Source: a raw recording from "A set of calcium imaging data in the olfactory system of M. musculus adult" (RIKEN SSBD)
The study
In vivo two-photon GCaMP imaging of the adult mouse olfactory system (sensory neuron cell bodies, their axon terminals in glomeruli, mitral/tufted cells). The collection compares activity during nasal airflow (natural breathing, artificial sniffing or continuous flow) and during odors at several dilutions.

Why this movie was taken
It is one odor trial among many: acetophenone 1:100 (inferred from the label) for 12 s in a tracheotomized mouse, with artificial sniffing at one cycle per 0.6 s (inferred). GCaMP3 reports calcium in mitral/tufted cells, inferred to be dendrites in glomeruli. Both panels show one 429 x 24 µm strip. Top: fluorescence (gray). Bottom: dF/F against the 48-53 s mean; black no change, red to yellow to white increase, blue to cyan decrease. Frames are 0.106 s apart, each the mean of 3 scans, covering 48.0-75.8 s of an 81 s recording; no clock is printed. Odor onset, about 55 s, is inferred from other trials in the series, not recorded; no breathing trace exists. Blurring and averaging limit fine detail; motion and bleaching are uncorrected, and detector offset is not subtracted.

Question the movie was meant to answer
Does fluorescence in this strip change around the odor period, where, in which direction and with what time course, and does any change follow the sniff cycle?

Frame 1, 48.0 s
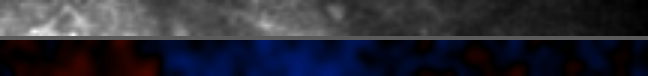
The mitral and tufted cells, the output neurons of the olfactory bulb, are at pre-odor baseline, about 7 s before the inferred odor onset. Each typically sends its apical dendrite into one glomerulus, where the tuft receives glutamate from sensory axons that share one odorant receptor. Periglomerular and other interneurons shape that input, so a glomerulus can be excited or suppressed. GCaMP3 reports the calcium that enters tufts during synaptic drive and spiking, smoothed over hundreds of milliseconds. Because the trachea is bypassed, artificial sniffing sets nasal airflow, which alone can drive sensory neurons, partly through their mechanosensitivity in other work. Acetophenone will test what odor adds to that rhythm.

The brightest neuropil, with fine strands that are probably dendrites, sits slightly above its baseline mean, while the neighbouring stretch sits slightly below. The switch between them is abrupt, near a step in resting brightness, and each block spans roughly 100-140 µm, about the size of a glomerulus. This suggests separate glomerular units fluctuating independently, perhaps at different sniff phases, but one frame cannot separate that from slow drift or tissue motion. In the dimmest tissue, small patches of both signs are probably noise on weak fluorescence.

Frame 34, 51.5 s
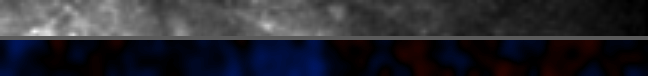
The mitral and tufted cells have not yet met the odor, but their tufts already follow a regular beat. Calcium rises and falls about every 0.60 s, the inferred artificial-sniff period, by roughly 11% from trough to crest in the block beside the brightest neuropil and 6% in the brightest neuropil. Sensory axons probably release glutamate with each pulse of nasal airflow. In other work artificial or steady airflow alone drives axons in about half of glomeruli [PMC13116878], and the bulb's output neurons lock to the sniff [PMC7378796].

The brightest neuropil crests about 0.1 s before its neighbour, and the timing switches at the step in resting brightness. This explains why 48.0 s caught the two with opposite signs: they were at different points of one cycle. Different receptor input, or a different mix of tufted and mitral dendrites, could set these phases. Sideways tissue movement is small and lacks a strong 0.6 s beat, and one moving sheet should not give two phases, so motion is probably not the main cause. The outer dim tissue beats only weakly, by about 2-3%.

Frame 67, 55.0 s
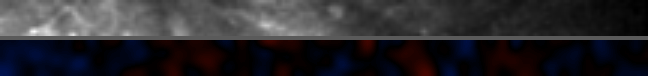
The mitral and tufted cells keep their airflow-paced beat, with no acetophenone response by the inferred onset. Calcium in the block beside the brightest neuropil still swings by about 11% every 0.60 s, the brightest neuropil by about 6%, and the brightest neuropil still leads by about 0.1 s. The modest rise near 54.3 s is an ordinary crest, and the low moments between 52.7 and 53.4 s fall at or near troughs, so none needs a separate spontaneous cause.

By 55.0 s the two blocks again differ because the adjacent block has only just passed its crest while the brightest neuropil is already near its trough. Crest height varies from sniff to sniff, with a taller one near 53.6 s in both blocks, as expected if they share the airflow but transmit it with different delays. The outer dim tissue stays almost flat, so its sensory axons or tufts are probably little driven by airflow alone.

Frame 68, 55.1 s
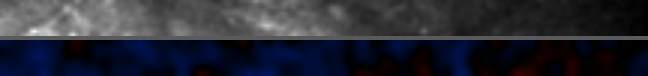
The mitral and tufted tufts show no clear acetophenone response at the inferred onset; they are simply entering the trough of another sniff. The brightest neuropil reaches its low point, and the adjacent block slips from about its mean to 3-4% below it within one 0.1 s frame, as it does near the end of earlier cycles.

The dip is no deeper than ordinary pre-odor troughs, so it is not evidence of odor-evoked suppression. Nor does its speed require tissue motion: every earlier cycle has lost a similar amount within about 0.3 s, so calcium clearance and GCaMP3 together are fast enough to follow this rhythm, even if they blunt it. Both blocks are low together because their phases differ by only about 0.1 s. The outer dim tissue, which hardly follows the airflow, stays near baseline. If the rhythm holds, the next upswing is due almost at once, so any odor response should be judged against it.

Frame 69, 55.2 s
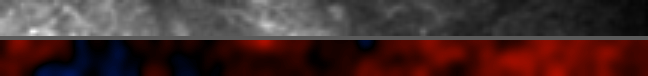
The mitral and tufted tufts may be starting to respond to acetophenone or to a new sniff, but one frame cannot yet establish that. Within 0.1 s, signal moves from near or below baseline to above it along most of the strip, so the 55.1 s dip did not last, which weighs further against suppression. The rise is strongest and most continuous in the dim tissue, weaker in the block beside the brightest neuropil, and patchy in the brightest neuropil, part of which stays below its mean.

If neural, sensory axons are probably exciting several glomeruli together, with calcium entering the tufts faster than it will clear. Strands in the dim tissue look clearer, as active dendrites would, but a focus shift could also reveal them. A small amount of added light would likewise give the largest fractional rise in dim tissue, although a local peak on a bright strand does not fit uniform light alone. A GCaMP3 response should outlast the next few frames.

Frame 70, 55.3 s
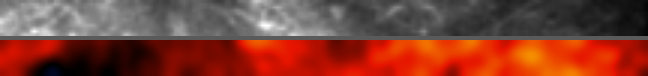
The mitral and tufted tufts are now taking up calcium across most of the strip, probably in their first strong response to acetophenone. The rise that began at 55.2 s has grown for a second frame and clearly exceeds the pre-odor beat, as expected while sensory axons release glutamate and GCaMP3 binds incoming calcium.

The response is uneven. It is largest in the dim tissue, where fine strands brighten while holding their positions, and strong around the bright strand in the block beside the brightest neuropil. Much of the brightest neuropil stays near baseline, although its outer end rises. Such differences suggest glomeruli receiving different receptor input or local inhibition. Added light alone would not favour that bright strand over dimmer tissue nearby, which weakens that explanation, but low resting fluorescence may still exaggerate the dim tissue's fractional rise. A focus shift is less likely, though not excluded. The rise begins when the next sniff's upswing is due, so odor probably arrived with that inhalation. In the outer tissue it has already reached about 40%, against a beat of 2-3% before.

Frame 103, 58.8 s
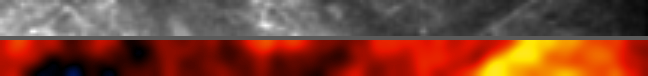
The mitral and tufted tufts respond to acetophenone with a raised calcium level that also pulses with each sniff. In the outer dim tissue, crests build over the first sniffs, about 67% at 55.5 s, 85% at 56.0 s and 89% at 56.6 s, then sag to 79% by 58.5 s. Each sniff now swings the signal by about 20%, against 2-3% before odor, so its sensory axons probably answer odor carried in by each sniff far more than airflow itself.

The block beside the brightest neuropil also stays active. Its level falls from an early peak, probably through sensory adaptation or presynaptic inhibition, but it still averages nearly 30% in the last two seconds, with sniff swings of about 18%. Its low signal at 58.8 s is a trough, not the end of the response.

The outer region's sharp oblique edge follows a clearer straight strand, probably a dendrite, and the region spans roughly 90 µm, so it may be one glomerulus. Part of the brightest neuropil stays near baseline and nearly loses its beat, from about 9% to 2%. Motion should not enlarge the rhythm in one place while shrinking it in another.

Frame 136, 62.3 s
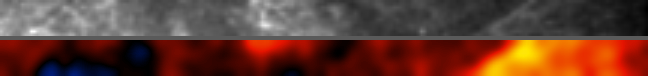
The mitral and tufted tufts keep pulsing with every sniff about 7 s after inferred odor onset, while the level beneath the pulses sinks slowly. In the outer probable glomerulus the sniff-averaged signal falls only from about 70% to the high fifties, and each sniff still swings it by about 19%, highest along the oblique edge. Its sensory axons therefore still supply strong, repeated drive.

The neighbouring dim tissue falls proportionally more, from about 33% to 17%, and the block beside the brightest neuropil from about 28% to 17%, with the strongest remnant around its bright strand. Sensory adaptation or presynaptic inhibition could trim these weaker inputs faster; in other work, habituation to a long odor reflects reduced peripheral input [PMC4585128]. The outer end of the brightest neuropil is not dropping out at 59.9 s: it swings between about 10-16% and 30% throughout.

One patch in the brightest neuropil drifts to about 5% below baseline, and its beat remains nearly absent. Local inhibition could do both. Bleaching could lower the patch but would not remove its rhythm.

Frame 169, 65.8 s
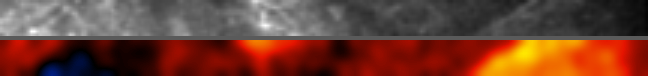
The mitral and tufted tufts have settled into a plateau that pulses with each sniff, about 7-11 s after inferred odor onset. The outer probable glomerulus averages about 53%, easing only slightly, and still swings by about 19% every 0.6 s, its strongest signal along the oblique edge. Sensory input still refills the tufts with calcium each cycle, with little further adaptation.

The weaker responses have largely stopped declining. The bright strand swings by about 23%, between crests near 30-40% and troughs near 10%, and most of the strip is low at 64.1-64.2 s because that is a shared sniff trough; signal recovers within the next two frames.

In the brightest neuropil, the larger below-baseline area stays near 5-6% below and hardly follows the sniff. A smaller patch crosses baseline repeatedly because it still pulses by about 4%, so its return at 65.1 s says nothing about whether inhibition lasts. The larger area remains a candidate for odor-driven suppression, but scattered light from active neighbours and slow drift limit the reading.

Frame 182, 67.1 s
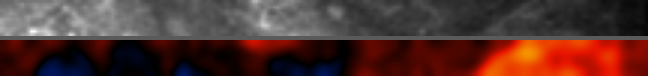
The tufts in the outer probable glomerulus are still in their odor plateau, and the fast change riding on it is the sniff rhythm. Signal bottoms at 66.0 s, crests at 66.2 s, bottoms again at 66.5 s, crests at 66.8 s and is falling again at 67.1 s. This 0.6 s cycle swings by about 20% in the outer glomerulus, 17% in the block beside the brightest neuropil and 8% in the brightest neuropil, and it has run through the whole odor period.

The swings are large where the odor response is large and nearly absent in the suppressed patch, which fits pulsed glutamate from sensory axons better than pulsation of the tissue. The strand dims at each trough because its calcium falls; a small focus change may add to it. Calcium clearance and GCaMP3 evidently follow a 0.6 s cycle, though they must blunt it.

The 67.1 s drop coincides with the inferred odor offset, but so far it looks like the ordinary fall into the next trough. A small part of the brightest neuropil stays below baseline even at both crests, leaving local suppression possible there.

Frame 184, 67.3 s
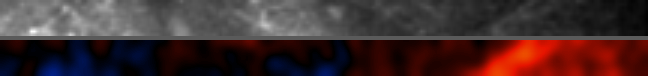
The mitral and tufted tufts in the outer probable glomerulus are probably beginning to lose calcium as acetophenone drive ends. The trough at 67.1 s should be followed by an upswing, but signal keeps falling through 67.2 and 67.3 s. The sniff that should have lifted it evidently brings too little odor: sensory axons release less glutamate and the tufts clear calcium.

The decline is uneven. The far part of the glomerulus falls closest to baseline, while the oblique edge, where the response was strongest, stays clearly raised. Tufts there may have loaded more calcium or still be firing. The block beside the brightest neuropil hardly falls between 67.1 and 67.3 s, which could be a blunted upswing if nasal airflow continues without odor. The outer fall, about 7% of resting signal per frame, is no faster than the falls within earlier sniff cycles, so it needs no focus shift.

The below-baseline area in the brightest neuropil spreads rather than recovers, giving no support yet for inhibition that ends with the odor.

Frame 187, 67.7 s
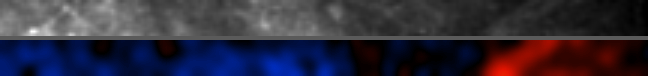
The mitral and tufted tufts in the outer probable glomerulus are now losing calcium steadily, as expected if acetophenone drive has ended. Their signal steps down in every frame from 67.3 to 67.7 s, from about 23% to 12%. The decline has lasted about 0.6 s since 67.1 s, a whole sniff cycle with no upswing, so it is loss of odor drive and not one more trough. The edge fades unevenly: its middle loses much of its signal while its inner end stays highest, perhaps because the tufts there loaded more calcium or still receive input.

The fall is strip-wide. The neighbouring dim tissue reaches baseline, and the block beside the brightest neuropil drops mostly below it, ending its brief pause at 67.3 s. The brightest neuropil also sinks further, which weakens suppression that lasts only as long as the odor. Tufts may be losing their airflow-paced drive to adapted sensory axons or lingering inhibition. A small focus shift could also lower everything, so the undershoot must persist to count as neural.

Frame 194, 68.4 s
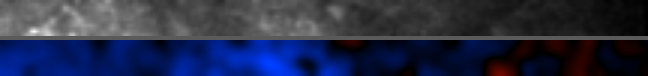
The mitral and tufted tufts in the outer probable glomerulus have cleared most of their odor-driven calcium about 1.3 s after the fall began, consistent with acetophenone drive ending and GCaMP3 lagging behind. The far part and the middle of the oblique edge approach baseline, with patches now slightly below it. Only the edge's inner end stays clearly raised, and it too weakens. The decline spans about two expected sniffs without a clear rebound, so resumed airflow drive is not evident here.

The undershoot elsewhere has persisted, so brief pulsation cannot explain it. It deepens most around the bright strand, where a weak odor response had remained. Tufts there may be losing their resting airflow drive because sensory axons are adapted, or because periglomerular inhibition or the cells' own after-hyperpolarization lingers. The strand also looks dimmer and softer, however, so a sustained focus shift remains possible. Gradual recovery over the coming seconds would favour a neural cause.

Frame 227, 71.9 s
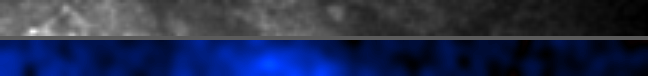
The mitral and tufted tufts in the outer probable glomerulus finish clearing their acetophenone-driven calcium. The inner end of the oblique edge, the last part still raised, is only faintly so at 68.9 s and reaches baseline or just below by 69.6 s, about 2.5 s after the fall began. The straight strand there fades too, so its earlier clarity probably reflected calcium.

The rest of the strip now has both a lower level and a weaker sniff beat. The undershoot is a plateau, deepest around the bright strand at about 16% below baseline. The 0.6 s beat persists but has shrunk from about 11% before odor to 4% in that block, and from 6% to 2% in the brightest neuropil. Bleaching or dimming by less than a fifth cannot shrink the rhythm by more than half, so the tufts are probably getting less from each pulse of airflow. Adapted sensory axons, lingering periglomerular inhibition or the cells' own after-hyperpolarization could do this. The tissue lies about 0.6 µm sideways from its pre-odor position, so a slight focus change may still add to the dimming.

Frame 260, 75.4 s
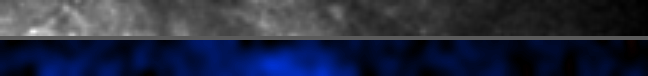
The mitral and tufted tufts in the block beside the brightest neuropil begin to recover from their post-odor undershoot, in both level and rhythm. Their sniff-averaged signal rises from about 13% to 8-9% below baseline, mainly from about 73 s, and each sniff's swing grows from about 4% to 6%. The crest at 74.6 s comes within about 2-4% of baseline. The lower signal at 75.4 s is the descent into the next trough, not a relapse. The brightest neuropil recovers too, its swing doubling to about 4%.

A returning beat fits sensory axons regaining their airflow response after adaptation, or fading inhibition; bleaching would not reverse. It remains short of the 11% and 6% seen before odor. The tissue also shifts back by about 0.3 µm near 73 s, so position may contribute to the change in level.

The outer probable glomerulus stays at or slightly below baseline and follows the sniff by only about 1-2%, close to its pre-odor behaviour. Its acetophenone response is over.

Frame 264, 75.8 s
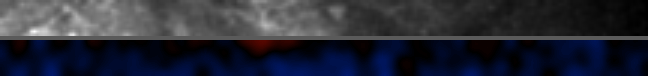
The mitral and tufted tufts beside the brightest neuropil rise with one more sniff as their post-odor undershoot lifts. Their signal reaches its trough at about 75.6 s, then climbs within 0.2 s to near baseline, with a patch by the bright strand slightly above it. The upswing comes on time, 0.6 s after the last, and the brightest neuropil again turns upward about a frame earlier, keeping the lead it had before odor. The outer probable glomerulus stays slightly below baseline, so added light is unlikely. The strand sharpens as it brightens, so a small focus change may add to the calcium signal.

Over the movie, airflow alone paced the inner blocks with different delays. Acetophenone then probably drove one outer glomerulus throughout the odor period and its neighbours more weakly, with every response pulsing at the sniff period. A patch of the brightest neuropil was held near or below baseline and nearly lost its beat. A seconds-long undershoot followed, with a weakened rhythm that was partly restored by the end; whether inhibition or sensory adaptation causes it remains unproven.

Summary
Mitral and tufted cells carry the olfactory bulb's output. Their tufts take glutamate from sensory axons sharing one odorant receptor, while local interneurons restrain the exchange, and GCaMP3 reports the resulting calcium. From 48.0 to 55.1 s, before odor, the tufts already pulsed every 0.60 s, probably driven by nasal airflow, with the brightest neuropil leading its neighbour by about 0.1 s. Signal began rising across most of the strip at 55.2 s, near the inferred acetophenone onset. One outer region, probably a single glomerulus, built to crests of about 85-90% at 56.0-57.2 s and sagged to a plateau lasting until about 67 s. Each sniff swung it by about 20%, against 2-3% before odor. The neighbouring tissue responded more weakly and declined more, but also pulsed until about 67 s. A patch of the brightest neuropil stayed near or below baseline and nearly lost its rhythm.

From 67.1 s, near the inferred offset, calcium fell, reaching baseline in the outer region by about 69.6 s. Most of the strip then sat below baseline, deepest around the bright strand, with a beat less than half its pre-odor size. Level and beat partly recovered from about 73 s. Sensory adaptation or lingering inhibition could explain this; slight focus drift may add to the change in level.

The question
Yes, on both counts, with timing inferred. Fluorescence changes around the odor period, chiefly upward. The rise starts at 55.2 s, is strongest and most lasting in the outer probable glomerulus (65.8 s), and decays from 67.1 s over about 2.5 s. Neighbours respond more weakly with a lower plateau, and a small area dips. An undershoot follows and is still partly present at the end. Three repeat trials of the series show the same sequence. Because onset and offset are inferred, the link to odor rests on timing.

The response follows a 0.60 s cycle, the inferred sniff period, before, during and after odor (for example troughs at 66.0 and 66.5 s and crests at 66.2 and 66.8 s). The same period appears in the repeats. Tissue motion is an unlikely main cause: the beat grows about eightfold in the outer region while shrinking in the suppressed patch, regions differ in phase, and sideways movement is small. Without an airflow trace, the phase relative to inhalation is unknown.

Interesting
1. Before odor, neighbouring blocks follow the same airflow with a delay of about 0.1 s, and the step lies at one sharp boundary. The delay recurs in the repeats. During odor, part of the leading block shifts later, toward its neighbour's timing. Different receptors, or different shares of mitral and tufted dendrites, could set these phases; scattered light from neighbours could mimic the shift. I am confident of the timing, not of its cause. A recorded airflow trace with sensory axons imaged alongside would test it.

2. The block beside the brightest neuropil undershoots most after odor, and its sniff beat shrinks from about 11% to 4% before partly returning. Bleaching cannot do that. Adapted sensory axons or lingering inhibition could. I have good confidence in the time course, low in the cause. Imaging sensory axons in the same glomeruli, then blocking GABA receptors locally, would separate them.

3. A patch of the brightest neuropil sinks about 5-6% below baseline during odor, and its beat falls from about 9% to 2% while its neighbours are excited, which could be lateral inhibition. Two of three repeats show the dip. Confidence is moderate for the lost beat and low for the mechanism, since the dip deepens after odor. A concentration series, with interneurons silenced, should show whether both effects depend on inhibition.

